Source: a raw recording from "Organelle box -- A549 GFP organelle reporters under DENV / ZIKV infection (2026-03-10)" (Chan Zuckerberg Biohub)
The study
Live A549 human lung adenocarcinoma cells, each well carrying one GFP-tagged organelle marker, were imaged in 3D every 6 h on a spinning-disk confocal in two uninfected replicate wells, a Dengue-infected well and a Zika-infected well. The collection allows one marker to be followed with and without virus.

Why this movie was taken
It is one of 32 uninfected control fields for the NPM1 marker (wells A1 and B1; this one is B1). No virus was added. Left: GFP-tagged NPM1, a nucleolus marker, as the archive's maximum projection, which may not span the cells' whole depth; shown at gamma 0.7 with fixed contrast, so the brightest parts can saturate. Right: label-free phase of the same field, one plane, reconstructed from brightfield. Machine-predicted nucleus and membrane channels are not shown. Scale 0.353 µm per pixel. Only 4 frames, 0, 6, 12 and 18 h after the first; cells can move, divide or detach unseen between them. No correction for bleaching, drift or focus was added. Fields of one well may overlap and are not independent replicates. The field was not chosen for what it shows.

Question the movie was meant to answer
In uninfected cells, do the distribution and brightness of GFP-NPM1, and the number, shape and position of the cells, change over 18 h, and if so how?

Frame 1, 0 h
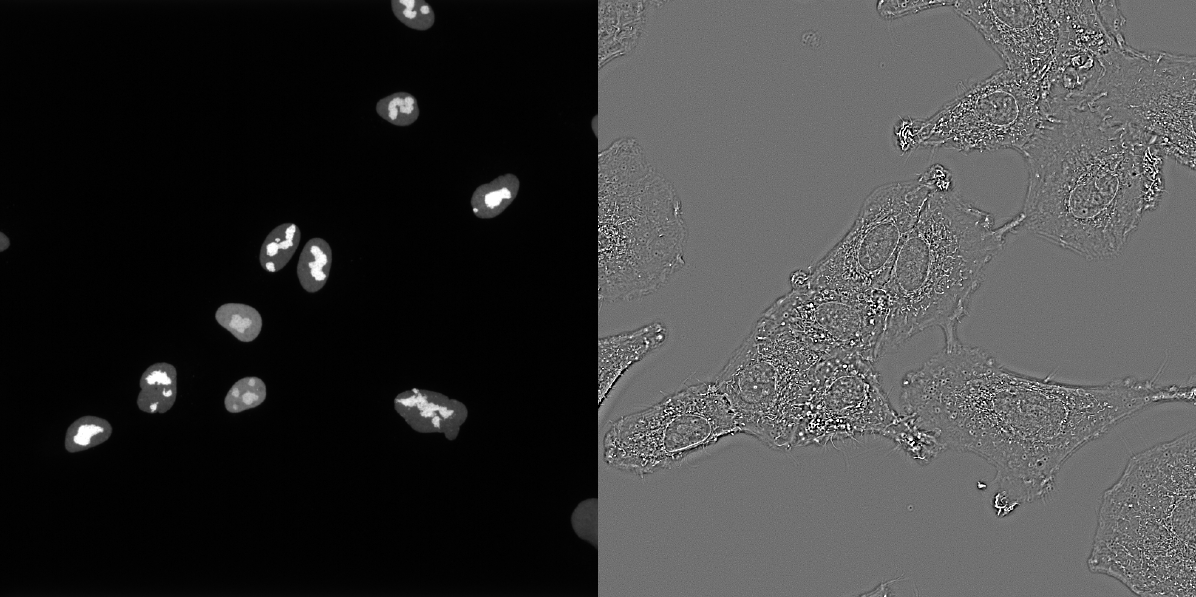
These A549 cells are in interphase and apparently making ribosomes: in every nucleus lying fully in view, NPM1 is concentrated in nucleoli over a weaker nucleoplasmic pool, with almost none in the cytoplasm. From other work, NPM1 forms pentamers that condense with rRNA and ribosomal proteins into the nucleolus's outer granular component (PMC5827731), where ribosomal subunits are assembled. It exchanges continually with the nucleoplasm, so its partitioning responds to rRNA synthesis, stress and the cell cycle; nucleoli dissolve in mitosis and re-form afterwards. With no virus added, this field probes how far that balance and the cell population drift by themselves over 18 h.

Most nuclei carry one to a few irregular, lobed nucleoli, probably fused from several rDNA-bearing chromosome regions. Two neighbours in the central cluster differ: their nucleoli are dimmer but their nucleoplasm is about twice as bright, so nucleoli exceed nucleoplasm about twofold instead of four- to sixfold. Their whole-nucleus signal is similar to that of the others, so tagged NPM1 looks differently partitioned, not merely less expressed. Cell-cycle stage, nucleolar stress or a different subclone could do this; one frame cannot say which. A large, well-spread cell has an oversized, budded nucleus (about 310 µm², against 140-210 µm² in the others) with a sprawling nucleolus, perhaps reflecting a replicated G2 genome or the aneuploidy common in this cancer line.

Phase shows flat, attached cells, some in a tight chain and others linked by thin processes, with ruffled or blebbed tips suggesting active edges. None is rounded for mitosis, and open substrate leaves room to migrate and divide.

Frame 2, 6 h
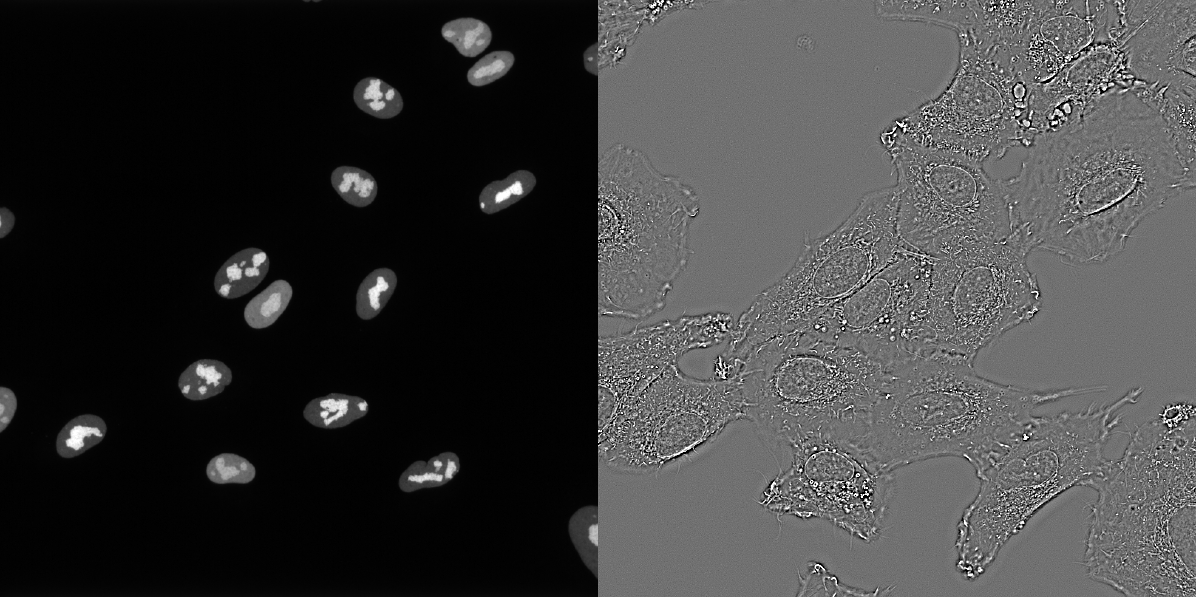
The population is rearranging and has probably grown by one division. Where the large, well-spread cell with the oversized, budded nucleus sat, two cells now have smaller nuclei, about 200 µm² each, with well-formed bright nucleoli. The likeliest explanation is an unseen mitosis, with NPM1 back in the daughters' nucleoli, which would mean that the big nucleus was probably in G2. Immigration is the alternative, and it probably explains the two extra nuclei near the top.

The two central cells with weak nucleolar contrast still have it after moving apart, and both top newcomers and one cell entering at the edge share it, again with nucleoli only about twice as bright as nucleoplasm. This argues against a brief post-mitotic state and favours a lasting difference in how NPM1 is partitioned, such as a subclone with different tagging or chronic stress.

Several tracked nuclei keep their nucleolar pattern. In five bright ones, nucleoli have dimmed by roughly a fifth while nuclear area has grown by about a tenth and total signal has barely fallen. Nuclear flattening or a shift of NPM1 fits that better than bleaching alone, though focus could contribute. Migration has closed the gap between the upper group and central cluster: one upper cell, recognisable by its nucleolar pattern, has moved about 30 µm toward the cluster.

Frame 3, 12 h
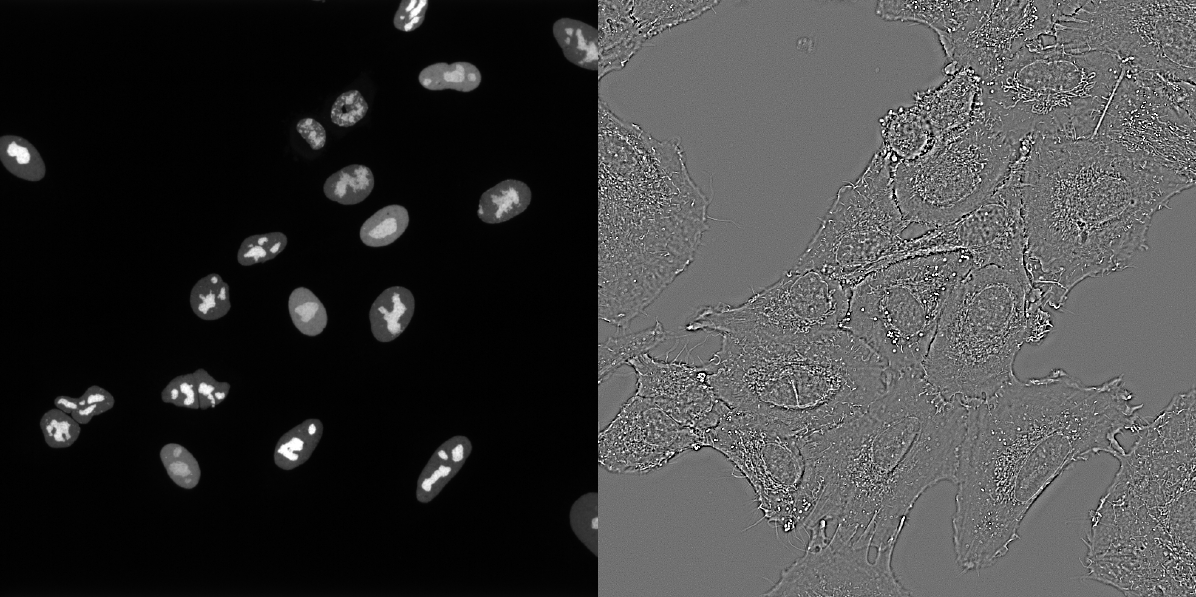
Several cells have probably divided since 6 h, and one pair is rebuilding its nucleoli. In the upper group, two small neighbouring nuclei replace one interphase nucleus; NPM1 is split among many specks, with a faint cytoplasmic haze, and their cells are compact in phase. This fits early G1. In other cells, NPM1 collects in prenucleolar bodies after mitosis, then in nucleoli as rRNA transcription resumes.

In the central cluster, a large nucleus has apparently given way to two smaller ones with formed nucleoli, and the touching lower-left pair may also be sisters. Nearby, a straight seam splits another nucleus within what looks like one cell. Each half has bright nucleoli, suggesting failed cytokinesis, though a deep envelope fold remains possible.

Four cells still show weak nucleolar contrast, supporting a lasting difference, though individual matches are uncertain. Some nucleoli dimmed while one lower-central nucleus stayed bright or brightened, so uniform bleaching is not the whole explanation.

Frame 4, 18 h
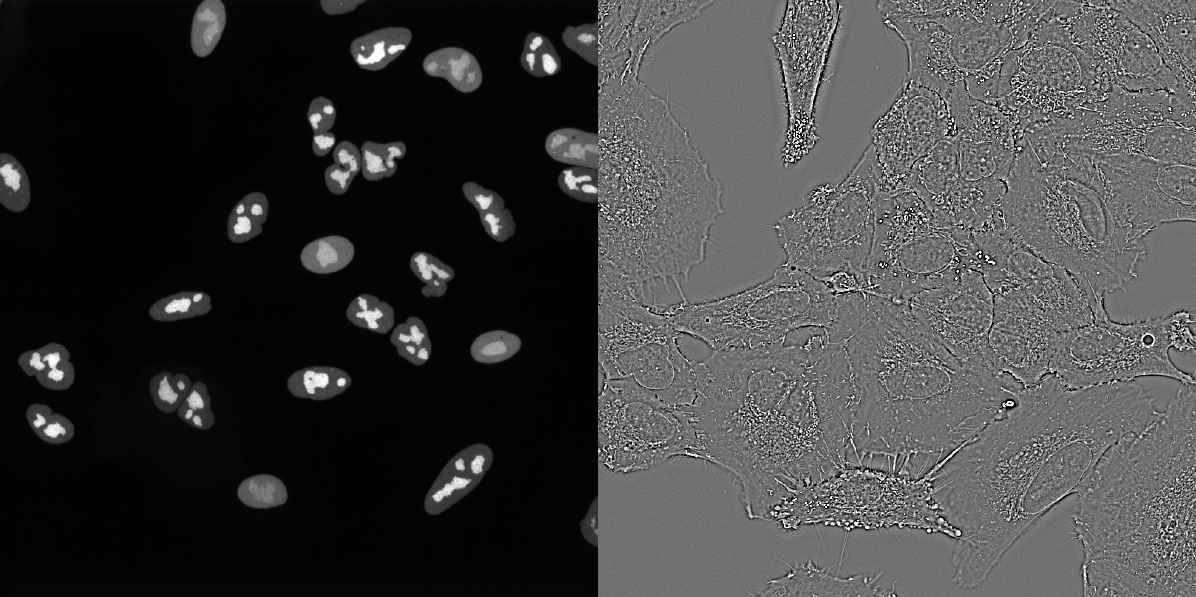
The population keeps growing while NPM1 stays nucleolar in nearly every cell. In the upper group, the two speckled nuclei are gone and the small, lobed nuclei now there have NPM1 gathered into a few solid nucleoli. Though matches are uncertain, this supports the early G1 reading: prenucleolar material has probably coalesced as rRNA synthesis resumed. Near the centre, three lobed nuclei stand where one large nucleus was, so at least one more unseen mitosis is likely, though which two are sisters is unclear. Immigration adds more: an elongated cell with weak nucleolar contrast has entered onto bare substrate.

The seamed nucleus is now two lobed nuclei side by side, and a faint haze of NPM1 fills the cytoplasm around both without a visible border. That shared cytoplasm favours a binucleate cell over separate sisters or an envelope fold. The haze was not detectable at 12 h, and the nucleoplasmic pool has dropped by about 40%, so NPM1 has escaped these nuclei. Rupture of a misshapen envelope, which in other cells spills nuclear proteins into the cytoplasm (PMC8928808), probably explains this in so flat a cell; a recent mitosis that failed to cleave is the alternative.

The four weak-contrast cells seen at 12 h can be matched and remain weak, one after migrating nearly 60 µm toward the open margin, strengthening the case for a lasting difference. One of them, now contracted and thick at the lower margin, has the least nucleolar contrast, perhaps nearing mitosis or retracting. Bright nucleoli in nearby cells keep their layout but look slightly dimmer, perhaps from flattening, focus or bleaching. Nothing suggests population-wide nucleolar stress.

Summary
These A549 cells keep NPM1 in a balance between nucleoli and a weaker nucleoplasmic pool. In other work, NPM1 condenses with rRNA and ribosomal proteins in the granular component (PMC5827731), where ribosomal subunits assemble; the condensate dissolves in mitosis and re-forms in the daughters. At 0 h, nine nuclei lay wholly in view, all in interphase, with compact, usually lobed nucleoli. By 6 h two cells occupied the place of one large, budded-nucleus cell, probably its daughters, and others had moved in at the top. At 12 h two small neighbouring nuclei held speckled NPM1 with a faint cytoplasmic haze, fitting early G1. By 18 h nuclei in that area had solid nucleoli, as expected if prenucleolar material coalesced, although identities are uncertain. Also at 18 h, a flat cell with two adjoining nuclei had leaked some NPM1 into its cytoplasm. Division and immigration turned a loose chain into a more continuous sheet with open margins. No mitosis was caught, so the divisions are inferred from nuclear pairs and replacements.

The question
The movie answers this partly. NPM1 stayed mainly nucleolar in all frames; the clearest departures were the speckled pair at 12 h, probably cell-cycle remodelling, and the leaking cell at 18 h. Nuclei, including those cut by the edge, rose from about 13 to 17, 20 and 28 (the seamed nucleus counted as one at 12 h and two at 18 h). Cells moved, spread and filled gaps, and more nuclei were small or lobed by 18 h. In the ordinary bright nuclei, typical nucleolar brightness fell by about a quarter over 12 h and partly recovered by 18 h, unevenly between cells; saturation, flattening, focus, bleaching and a changing set of cells prevent a firm brightness trend. Six-hour gaps cannot cleanly separate division from immigration. This one field shows drift in an uninfected culture; it cannot set the normal range or show a virus effect.

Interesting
1. Some cells have dim nucleoli in a relatively bright nucleoplasm in every frame: two at 0 h, six at 18 h. Their nucleoli are only about twice as bright as nucleoplasm, against roughly four- to sixfold in most others, yet total nuclear signal is similar. The same class appears in three other uninfected fields, across both wells. Lower expression alone should dim both pools, so altered partitioning or a subclone with different tagging is more likely. The state is clear, its cause a guess. Test with total NPM1 and fibrillarin staining, nascent-rRNA labelling, FRAP and sorted clones.

2. A nucleus with no seam at 6 h is seamed at 12 h and is two lobed nuclei at 18 h, when NPM1 haze fills one unbroken cytoplasm around both. A binucleate cell after failed cytokinesis is likely. The late haze and the roughly 40% fall in nucleoplasmic NPM1 suggest envelope rupture, with moderate confidence; a failed mitosis shortly before 18 h remains possible. Test with membrane and lamin markers, a rupture reporter such as cGAS, DNA content and imaging every few minutes.

3. Several nuclei at 18 h are constricted or multilobed, mostly in or near probable daughter groups. In another uninfected field, a metaphase cell is followed 6 h later by two lobed nuclei, and here a notched probable daughter at 6 h looks smoother at 12 h. Lobing may therefore often be a passing post-mitotic shape; mitotic errors, crowding or imaging stress could add to it. Three other uninfected fields show no consistent rise, so confidence in a general increase is low. Test by scoring lamin-stained nuclei against time since division, with unimaged controls and micronucleus counts.

